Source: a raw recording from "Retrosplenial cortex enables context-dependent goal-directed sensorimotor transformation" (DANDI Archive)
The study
Thirsty head-fixed mice learn to lick for water within 1 s of a 3 ms single-whisker deflection, but only during one of two background noises, alternating every 20 trials; licking after a 10 ms tone is always rewarded. It asks how context changes cortical activity flow from sensation to movement.

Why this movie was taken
One of many sessions, not chosen for content; may be uneventful. Awake mouse RD052, left dorsal cortex through the skull, widefield; GCaMP6f in layer 2/3 excitatory neurons (line inferred; file says GFP). Brighter means more population calcium, but blood volume and movement also alter brightness; no haemodynamic or motion correction. One dF/F panel, -2.2% (black) to +5.6% (white), minus each pixel's 25th percentile; 15 raw frames (100 Hz) averaged per frame, 0.15 s apart, 0-29.85 s. Pixels 27.8 µm, enlarged 2x; single cells unresolved. Anterior right, lateral up, midline bottom (possibly rotated or mirrored); top right corner outside brain. Approximate positions (x,y %): whisker S1 (36,42), S2 (34,26), auditory (26,18), tongue/jaw S1 (61,41), tongue/jaw M1 (74,52), anterolateral motor (80,66), whisker M1/M2 (70,81), retrosplenial (43,90). Pink noise (whisker rewarded). Events: 2.9 s whisker deflection, lick ~3.2 s, water; 15.8 s no-stimulus trial, no lick response; 25.8 s tone, lick ~26.1 s, water. Other movements unlisted.

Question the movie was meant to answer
Does cortical fluorescence change around the whisker, no-stimulus and tone trials, where and when, and does it change at other times?

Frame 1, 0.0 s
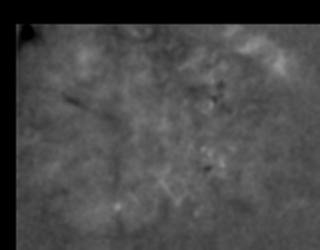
The layer 2/3 excitatory neurons of this mouse's left dorsal cortex are close to their quiet level, with no region standing out as strongly active. These cells carry GCaMP6f, which brightens when spiking lets calcium in, so each spot reports the pooled activity of many cell bodies and their processes. A whisker deflection normally reaches whisker S1 through brainstem and thalamus, then S2 and whisker motor cortex. Licking engages tongue and jaw sensory and motor areas, and a tone engages auditory cortex. The experiment asks how context gates the route from touch to lick; here the pink noise means that a whisker touch is rewarded, and the first touch comes at 2.9 s.

Most of the cortex sits only slightly above its own low baseline, and whisker S1 and the motor areas do not stand out from their surroundings. A faint patch near auditory cortex could reflect the continuous noise, but one frame cannot show that. The thin dark branches are probably surface vessels, where blood absorbs light. The fine bright and dark pairs beside vessel-like structures, and the bright arc at the anterolateral brain edge, more likely reflect small brain shifts or blood changes than local firing.

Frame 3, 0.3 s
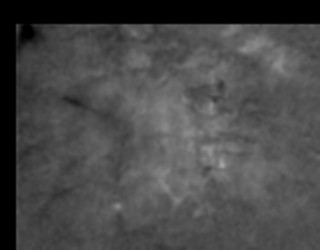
Layer 2/3 activity is probably fluctuating spontaneously, with small patches rising and fading in different regions before any stimulus. The patch near auditory cortex is gone by about 0.15 s, so a sustained response to the continuous noise is now less likely. A weak rise posteromedial to whisker S1 appears at that point and has largely faded by 0.3 s. Meanwhile the cortex between whisker S1 and tongue/jaw S1 brightens over two successive frames, and a small patch lights up more laterally.

GCaMP6f signals can rise and decay this fast, and in other awake mice somatosensory cortex is often active around whisker, limb or face movements. An unlisted movement is therefore possible, but ongoing activity would look the same. The changes are small, about the size of frame-to-frame flicker. Dark vessel-like lines sharpen just anterior to the brighter zone, so a slight brain shift may contribute.

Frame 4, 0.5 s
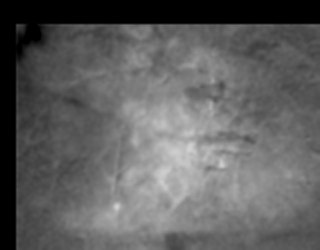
Layer 2/3 neurons across much of the dorsal cortex have probably become more active together, well before the first whisker touch, so the task stimulus cannot be the cause. The rise is strongest medial to whisker S1 and posteromedial to tongue/jaw S1, probably limb and trunk somatosensory cortex. It extends more weakly into medial frontal cortex, including near whisker M1/M2, and toward the posterior midline, while auditory and other posterolateral cortex brightens less.

At roughly 3% in the centre, this exceeds the earlier flicker, so the weak brightening at 0.3 s may have been its start. In other awake mice, limb movement, whisking or a rise in arousal produces similarly broad activity, so an unlisted body movement is a good guess. The brain probably shifted too: vessel-like lines sharpen, the anterolateral bright arc disappears and the dark posterolateral corner enlarges. A mouse of the same study carrying calcium-insensitive GFP (line inferred) also brightens broadly and smoothly when it licks, most of all at the midline. The frontal and midline part may therefore not be firing, whereas the stronger limb and trunk part is more likely neuronal.

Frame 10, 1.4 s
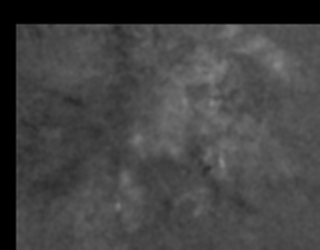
The broad activation narrows into a strong, brief burst in cortex between whisker S1 and the midline, probably limb and trunk somatosensory cortex. By 0.6 s the layer 2/3 neurons in a compact focus posteromedial to tongue/jaw S1 reach the display ceiling (at least 5.6%), and a wider posteromedial zone joins them. Medial frontal cortex fades by 0.8 s, when a lateral patch is still active. The focus then dims and is nearly gone by 1.2 s, a decay GCaMP6f can follow once firing drops.

With no task stimulus yet, a limb or postural movement sending touch and proprioceptive input remains the best guess. The posterolateral dark corner shrinks and disappears as the burst fades, consistent with a shift and return of the brain, which alone would not easily produce such a focus. By 1.4 s much of the former active zone is darker than its surroundings, perhaps because delayed blood inflow absorbs light. A faint anterolateral patch appears, but could be residual motion at the brain's edge.

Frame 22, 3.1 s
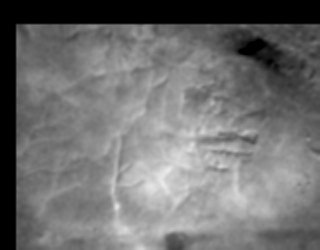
Layer 2/3 of whisker S1 and S2 probably responds to the rewarded touch within the first frame after it, on top of activity that began earlier. Through 2.0 s the cortex stays mostly quiet, apart from brief foci anteromedial to whisker S1 and near retrosplenial cortex at 1.5-1.7 s. The posteromedial dark zone lasts to about 2.2 s, fitting slow blood inflow. Posterior cortex brightens from about 2.1 s, followed by probable limb and trunk cortex at 2.5 s, so an unlisted movement or arousal probably precedes the touch. Whisker S1 then dims to under 1% by the deflection frame, when a patch lies near auditory cortex.

At 3.0 s, two spots at whisker S1 and S2 together gain about 1%, while the surrounding cortex gains about 0.3% and tongue/jaw S1 does not change. The same pair of spots follows whisker deflections in another session of this mouse, without a lick, and in other mice deflection evokes these two foci first (PMC8285666). By 3.1 s the rise is broad and strongest in medial somatosensory and medial frontal cortex, including near whisker M1/M2. Vessels stand out in relief and the anterolateral edge turns black, so the brain has shifted as licking starts. A mouse carrying calcium-insensitive GFP shows midline and frontal rises of 1-4% with its lick, so little of that spread can be assigned to firing.

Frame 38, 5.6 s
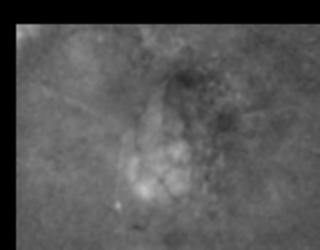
Around the first lick and water, limb somatosensory cortex becomes intensely active within a broad brightening that then subsides to a local focus. At 3.6-3.8 s layer 2/3 reaches the display ceiling posteromedial to tongue/jaw S1, nearly where the pre-touch burst peaked, probably in forelimb cortex; whisker S1 no longer stands out. A GFP mouse of the same study shows no such compact focus when it licks, so this part is probably calcium, perhaps from limb or postural movement accompanying licking. The focus fades by 4.3 s. Medial frontal and midline cortex, including near retrosplenial, stays bright until about 4.7 s, but the GFP mouse brightens there too, so this need not be firing.

Vessel relief and the dark anterolateral edge persist as long and largely vanish by 5.0 s, so the brain probably stayed displaced while the mouse licked. Probable limb and trunk cortex then brightens again, farther posteromedially and near hindlimb cortex, to about 4% at 5.4 s, with a weaker patch near auditory cortex; both are fading by 5.6 s. Dark vessel-like lines cross this zone, and dark patches around tongue/jaw S1 may reflect delayed blood inflow. Two thin streaks outlast the relief and have counterparts in the GFP mouse, so they are not neuronal.

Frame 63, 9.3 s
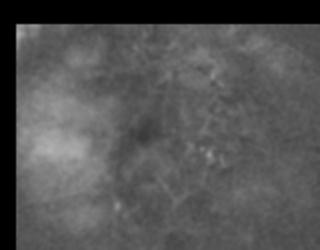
Between trials, the cortex moves from the movement-linked state around licking to a sequence of smaller, probably spontaneous activations, mainly in limb, auditory and posterior cortex. By 6.2 s the limb and trunk focus has reversed to well below its surroundings, with vessel-like lines dark. Delayed blood inflow after the burst fits: a mouse carrying calcium-insensitive GFP darkens even more, about 1.2-1.5 s after its lick-related brightening. Most of this darkness lifts by 6.8 s, when layer 2/3 neurons just medial to whisker S1, more lateral cortex and a zone near retrosplenial brighten.

Probable limb and trunk cortex joins at 7.1-7.4 s, at about 2%, in its posteromedial part near hindlimb cortex. By 7.5-8.1 s only small foci remain. Posterior cortex, probably visual areas, activates at 8.6-8.7 s and fades by 9.0 s, when a separate focus appears in auditory cortex without a tone. At 9.3 s the posterior zone returns abruptly and over a wider area. With no listed stimulus, internally generated activity or a change in arousal are good guesses, though an unlisted movement or input from light or sound could also drive it.

An anterolateral edge patch stays bright from 6.2 to 8.7 s before fading; displacement remains possible there. The unchanging bright point near the midline is probably not neuronal firing.

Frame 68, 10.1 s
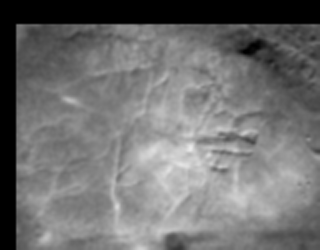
The cortex switches from fluctuating posterior activity to a broad, probably movement-linked state, with no listed stimulus or lick. Layer 2/3 activity in the probable visual areas goes on waxing and waning: it drops by 9.4 s, returns by 9.8 s and weakens again by 9.9 s. A compact focus then appears between whisker S1 and the midline, slightly posterior to where the earlier bursts peaked. By 10.1 s a wide medial somatosensory zone and medial frontal cortex, including near whisker M1/M2, have brightened to roughly 3-4%, while whisker S1 shows no separate focus.

Vessel relief and the black anterolateral edge return, much as around the rewarded lick. An unlisted limb or postural movement, perhaps with spontaneous licking, is therefore a good guess. The relief starts with the focus at 9.9 s, and a mouse carrying calcium-insensitive GFP shows rises of similar size at the midline, and of about half this size frontally, when it licks. The frontal and midline part may therefore be mostly displacement or blood, and these frames cannot show whether firing preceded movement. The bright point near the midline now lies on a vessel-like line, supporting a vascular origin.

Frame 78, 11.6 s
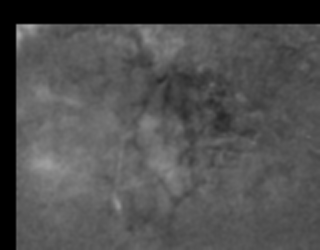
The movement-linked state peaks, contracts to limb cortex and then ends, still with no listed stimulus or lick. Until about 10.7 s, medial frontal cortex near whisker M1/M2 and the midline stay bright together with medial somatosensory cortex. By 10.8 s the frontal signal fades, while layer 2/3 neurons just posteromedial to tongue/jaw S1 brighten strongly. By 11.1 s the brightest focus lies farther posteromedially, and a separate lateral patch is active. In mouse S1 the hindlimb area lies posteromedial to the forelimb area (PMC10097678), so input may be passing from one limb or body part to another, though this is a guess.

Both foci weaken from 11.3 s and are gone by 11.6 s. By then cortex around tongue/jaw S1 has darkened, and nearby vessel-like lines are dark, as delayed blood inflow would produce. The black anterolateral edge recovers over the same period, so the brain's return probably contributes to this fast drop. Weak activity remains medial to whisker S1, and a small posterior patch, probably visual, reappears as earlier between trials.

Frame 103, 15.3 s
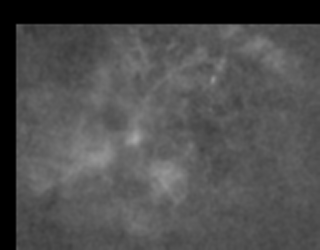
The cortex passes through a blood-dominated trough, one more broad activation and then scattered local activity, all before the 15.8 s no-stimulus trial. By 12.2 s probable limb and trunk cortex has fallen to the display floor, crossed by dark vessel-like lines. About 1 s after the 11.1 s focus, this repeats the dip at 6.2 s and supports delayed blood inflow masking the calcium signal. The anterolateral edge also brightens again, so displacement may contribute. At 12.5 s posterior cortex, probably visual, suddenly rises to about 2% beside the still dark trough, and by 12.8 s it has largely faded.

By 13.5 s medial somatosensory and medial frontal cortex brighten together, peaking at 13.7-13.8 s posteromedial to tongue/jaw S1, probably with another unlisted movement. This fades by 14.1 s, leaving a compact focus posterior and slightly medial to whisker S1, perhaps in visual cortex, which peaks at 14.3-14.4 s as layer 2/3 neurons there probably fire together briefly. That area is dark by 14.7 s. By 15.3 s weaker foci appear just medial to whisker S1, in posterior cortex and in probable limb or trunk cortex. With no listed stimulus, spontaneous activity or small movements could explain them.

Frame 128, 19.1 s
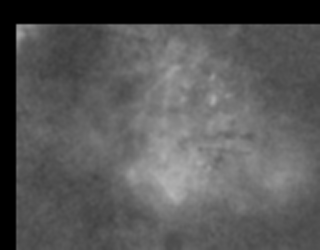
The cortex becomes strongly active close to the no-stimulus trial, so neither a whisker touch nor a rewarded lick is needed for this pattern. A weak limb focus is already present before 15.8 s. At 15.9-16.1 s layer 2/3 neurons posteromedial to tongue/jaw S1, probably in limb and trunk cortex, near the display ceiling, with weaker activity reaching frontal cortex and no separate whisker S1 focus. An unlisted movement is the best guess. The posterolateral corner darkens as in the first burst, so brain displacement may contribute.

The burst is largely gone by 16.5 s. By 17.1 s cortex near tongue/jaw S1 is only slightly dark, so this burst leaves at most a weak undershoot, while a patch just anterior to whisker S1 is active without a deflection, perhaps through spontaneous whisking. Cortex near retrosplenial brightens briefly at 17.4 s. Medial somatosensory cortex rejoins by 17.6-17.9 s, dips, and strengthens at 18.5 s together with frontal cortex. The frontal signal drops while a strong limb focus peaks at about 4% at 18.8-18.9 s and moves posteromedially, as around 11.1 s. By 19.1 s it is fading, and a frontal patch lies near the anterolateral motor area. That patch could reflect movement preparation, but no lick is listed.

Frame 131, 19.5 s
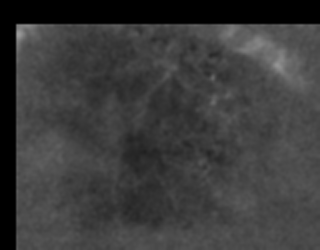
The movement-linked state shuts off quickly. Firing in layer 2/3 of medial somatosensory and frontal cortex probably drops first, so GCaMP6f releases its calcium and dims. The posteromedial focus, near 3% at 19.1 s, and the patch near the anterolateral motor area lose much of their signal by 19.2 s and are no longer distinct by 19.4 s.

At 19.5 s cortex between whisker S1 and the midline falls below its surroundings, darkest posterior to the former focus. Falling calcium alone would mainly return the signal toward its resting level, so something else probably adds to the undershoot. Delayed blood inflow from the 17.9-19.1 s activation is possible, but the surface branches are slightly bright instead of dark, unlike in the dips at 5.9-6.2 and 12.2 s, so the case for blood is weaker here. The mismatch with the focus shows that the dip is not a simple negative of the preceding activity. The anterolateral edge brightens from 19.2 s, as it did with those earlier dips, so the brain may also be shifting. Weak posterior activity, perhaps visual, is less affected.

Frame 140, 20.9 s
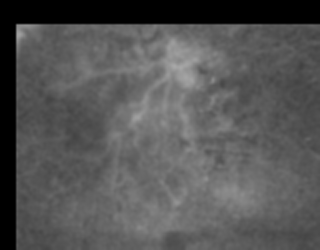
Layer 2/3 neurons between whisker S1 and tongue/jaw S1, and lateral to both, fire a strong, brief local burst with no listed stimulus. The trough between whisker S1 and the midline persists until 20.0 s, apart from a brief posterior brightening at 19.7 s, and then this lateral patch begins to brighten. It jumps to about 3.5% by 20.1 s, with a weaker medial frontal rise, and has largely faded by 20.4 s. Its position, unlike the earlier limb and trunk focus, suggests face or mouth input, perhaps from an unlisted orofacial movement, but spontaneous firing is possible.

Weak activity then appears posterolaterally and, by 20.7 s, near the posterior midline. By 20.9 s a smaller patch returns near the lateral burst site, and medial frontal cortex near whisker M1/M2 brightens moderately. From about 20.1 s the surface branches fanning out from the lateral edge stand out bright, mostly without dark partners, while the anterolateral edge is still bright and unmoved. Reduced blood absorption, perhaps from constriction, is therefore a plausible cause. The anterolateral edge loses its brightness only by 20.9 s, so a brain shift probably begins there.

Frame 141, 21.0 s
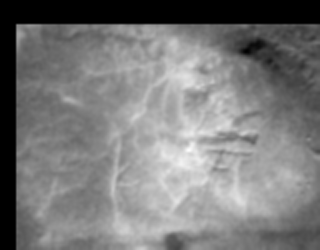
The cortex switches within 0.15 s into the broad movement-linked state again, with no listed stimulus or lick. Signal rises to roughly 3-4% posteromedial to tongue/jaw S1, probably with layer 2/3 firing in limb and trunk cortex, and across medial frontal cortex as far as the anterolateral motor area. The smaller patch lateral to tongue/jaw S1 stays active and strengthens, so face or mouth input may be joining limb input. Whisker S1 shows no separate focus. The weaker frontal and lateral activity at 20.9 s came first, but these frames cannot show whether it prepared the movement.

The anterolateral edge turns black and vessels near the tongue/jaw areas stand out in dark relief, as around the rewarded lick, so spontaneous licking is possible. Licking also brightens the midline and medial frontal cortex of a GFP mouse of this study within one or two frames, so displacement or blood probably accounts for part of the frontal and midline rise here. New bright vessel-like branches appear posteriorly together with the edge change and are probably relief; the lateral branches were bright before the edge moved, so displacement alone does not explain those.

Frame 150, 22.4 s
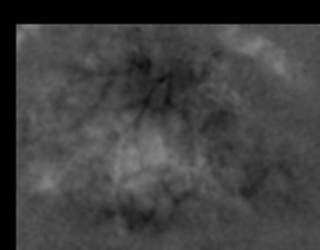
The movement-linked state persists for most of a second, ends in an intense limb or trunk burst, then collapses, with no listed stimulus or lick. From 21.3 to 21.6 s medial somatosensory, medial frontal and tongue/jaw cortex stay broadly bright, probably through continued movement. By 21.8-21.9 s layer 2/3 neurons posteromedial to tongue/jaw S1 reach the display ceiling across a compact zone. Whisker S1 and S2 rise with it to about 3%, while the frontal signal falls. Vessel relief and the black anterolateral edge are fading as this focus appears, so displacement alone is an unlikely cause. A new limb movement or postural adjustment, perhaps with whisking, is a good guess.

By 22.2 s about half of the focus is gone, and by 22.4 s nearly all of it. GFP6-like dimming of GCaMP6f can be this quick once firing stops, but brain return and blood inflow probably hasten the drop. At 22.4 s the darkest tissue lies anterolateral to whisker S1, where the lateral branches have turned from bright to dark within about 0.3 s, as vessels filling with blood would. Smaller dips lie at tongue/jaw S1 and near retrosplenial. Part of the burst zone remains slightly bright, perhaps because leftover calcium offsets incoming blood there.

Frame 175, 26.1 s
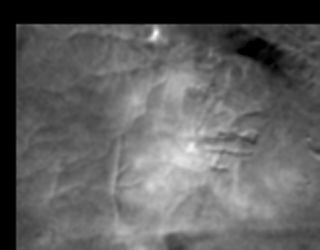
The cortex passes through its deepest blood-dominated trough, recovers, and enters a broad lick-linked state only after the tone. By 22.9 s most somatosensory and lateral cortex sits at the display floor, about 1 s after the 21.9 s burst. This repeats the earlier delays and supports incoming blood masking calcium. A bright and dark pair that appears at the lateral edge from about 23.3 s and then stays shows that the brain also settled in a slightly different position. By 23.6 s a strip medial to whisker S1 is active while vessels stay dark, and by 24.3 s most of the dip has lifted.

At 25.2-25.5 s, before the 25.8 s tone, layer 2/3 neurons near whisker S1 and across medial somatosensory cortex brighten to about 1.5%, probably with whisking or limb movement. Most of this has subsided when the tone sounds, leaving a weak whisker S1 patch. A new, broad rise begins in the next frame, at 26.0 s, together with darkening of the anterolateral edge. By 26.1 s, around the lick, signal is strongest posteromedial to tongue/jaw S1 and extends into medial frontal cortex. Auditory cortex gains no more than its neighbours, though a brief tone response could be diluted. Vessel relief and the black edge show that movement starts with this rise, so displacement probably inflates it.

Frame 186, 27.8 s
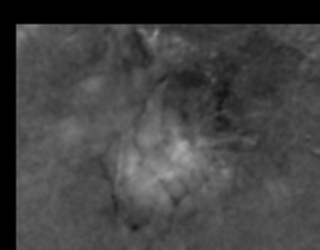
The rewarded lick after the tone is followed by an intense limb or trunk burst, then a slower decline of the broad lick-linked state. By 26.4 s layer 2/3 neurons posteromedial to tongue/jaw S1 reach the display ceiling, about 0.3 s after the lick, and stay there until 26.7 s. The whisker trial produced a similar focus about 0.4 s after its lick, so this pattern probably belongs to licking, water intake and posture rather than to either cue. A mouse carrying calcium-insensitive GFP shows no such focus after licking, which supports real firing here. Auditory cortex and whisker S1 show no distinct focus.

The focus is gone by 27.0 s, and a weaker one appears farther posteromedially, near hindlimb cortex, at 27.3 s. Medial frontal and midline cortex stays bright until about 27.3 s, as long as vessel relief and the black anterolateral edge last. Because the GFP mouse brightens there too, this lasting part need not be firing. Two thin streaks resembling those after the first lick again outlast the relief and are not neuronal.

By 27.8 s tongue/jaw S1 and nearby vessels are dark, fitting delayed blood inflow, whereas limb and trunk cortex remains moderately bright, perhaps through continued movement.

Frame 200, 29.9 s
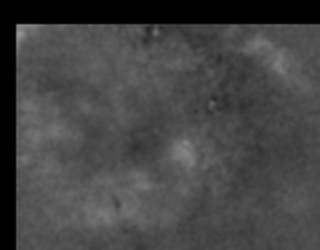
The movement-linked activity holds on in probable limb and trunk cortex, then gives way to another blood-dominated trough and a return to small local activity. By 28.1 s layer 2/3 activity there has shifted slightly posteromedially, and weaker patches near whisker S1/S2 and in posterior cortex have joined without a deflection, perhaps through whisking. Nearly all of this fades by 28.5 s. The branching vessels already crossing the bright zone become darkest at 28.8 s, supporting inflow that begins before calcium falls and outlasts it. The anterolateral edge also brightens, so a brain shift may contribute.

The trough largely lifts by 29.6 s, posteromedial cortex toward retrosplenial brightens weakly, and by 29.9 s a compact focus reappears posteromedial to tongue/jaw S1, perhaps with another small movement.

Over the whole recording, the strongest signals recur in this limb and trunk zone with or without trials. The rewarded touch at 2.9 s was followed by a small, paired rise in whisker S1 and S2 at 3.0 s, while no distinct auditory response to the tone was resolved.

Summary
Layer 2/3 excitatory neurons in this awake cortex alternate between quiet, small local activations and broad, probably movement-linked states. GCaMP6f reports their pooled calcium, with blood volume and brain displacement superimposed. Activity is low at 0.0 s, then a pre-stimulus burst peaks around 0.6-0.8 s in probable limb cortex, posteromedial to tongue/jaw S1. The rewarded touch is followed at 3.0 s by a small paired rise in whisker S1 and S2. Broad states spanning medial somatosensory and medial frontal cortex occur around both rewarded licks (about 3.1-4.6 s and 26.0-27.3 s). Similar states occur without a listed stimulus or lick (10.1-11.3 s and 21.0-22.1 s). The limb focus reaches the display ceiling at 0.6, 3.6, 21.9 and 26.4 s, and is strong at 5.4, 15.9 and 18.9 s. Dark troughs follow several bursts (6.2, 12.2, 22.9 and 28.8 s), probably as delayed blood inflow absorbs light. Between these states, local patches appear in probable visual cortex (8.7, 9.3 and 12.5 s), auditory cortex (9.0 s), lateral cortex between whisker and tongue/jaw S1 (20.1 s) and elsewhere. By 29.9 s, only weak, local activity remains.

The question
Partly answered. Fluorescence changes around all three trials. In the first frame after the touch, spots at whisker S1 and S2 gain about 1%, against about 0.3% in surrounding cortex. No other step in the recording matches so well the pattern evoked by whisker deflection, without licking, in another session of this mouse. Small rises precede both cues (2.3-2.7 s and 25.2-25.5 s), and both wane before or at the cue; the broad rises begin after it, at 3.1 and 26.0 s, together with brain displacement at lick onset. Auditory cortex gains no more than its neighbours after the tone, though 0.15 s averaging could dilute a brief response. Near the no-stimulus trial, limb cortex is bright at 15.9-16.1 s and dim by 16.5 s. Comparable or larger changes occur at other times (0.6, 10.1, 21.0 and 21.9 s), so the broad responses cannot be assigned to a cue. In a mouse of the same study carrying calcium-insensitive GFP (line inferred), licking brightens midline and medial frontal cortex by 1-4%, so those parts need not be neuronal. With only pink noise, sensation-to-movement flow and context remain unresolved.

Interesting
1. The whisker S1/S2 response is small beside ongoing activity and is overtaken within about 0.15 s by the lick-linked brightening. I am fairly sure of the response, but it is one trial. Averaging many trials at the full 100 Hz rate in both noises would show whether context changes it or only what follows.

2. The compact limb focus is probably real firing: it reaches more than 5%, while the GFP mouse stays at or below about 3% at that site and shows no focus. It follows both licks by 0.3-0.5 s but also occurs without them, and often moves posteromedially, from probable forelimb toward hindlimb cortex (11.1, 18.9 and 27.3 s). Limb or postural feedback is a good guess. Body-part video, limb-evoked maps and motion-corrected imaging would test it.

3. Troughs often follow bursts by about 1 s (11.1 to 12.2 s; 21.9 to 22.9 s), with dark vessels. The GFP mouse shows equally deep troughs 1.2-1.5 s after its lick-related brightening, so no calcium change is needed and functional hyperaemia is likely. The dip at 19.5 s lacks dark vessels and may differ. Interleaved calcium-independent excitation near 405 nm and green reflectance in this mouse would separate blood from reduced firing.

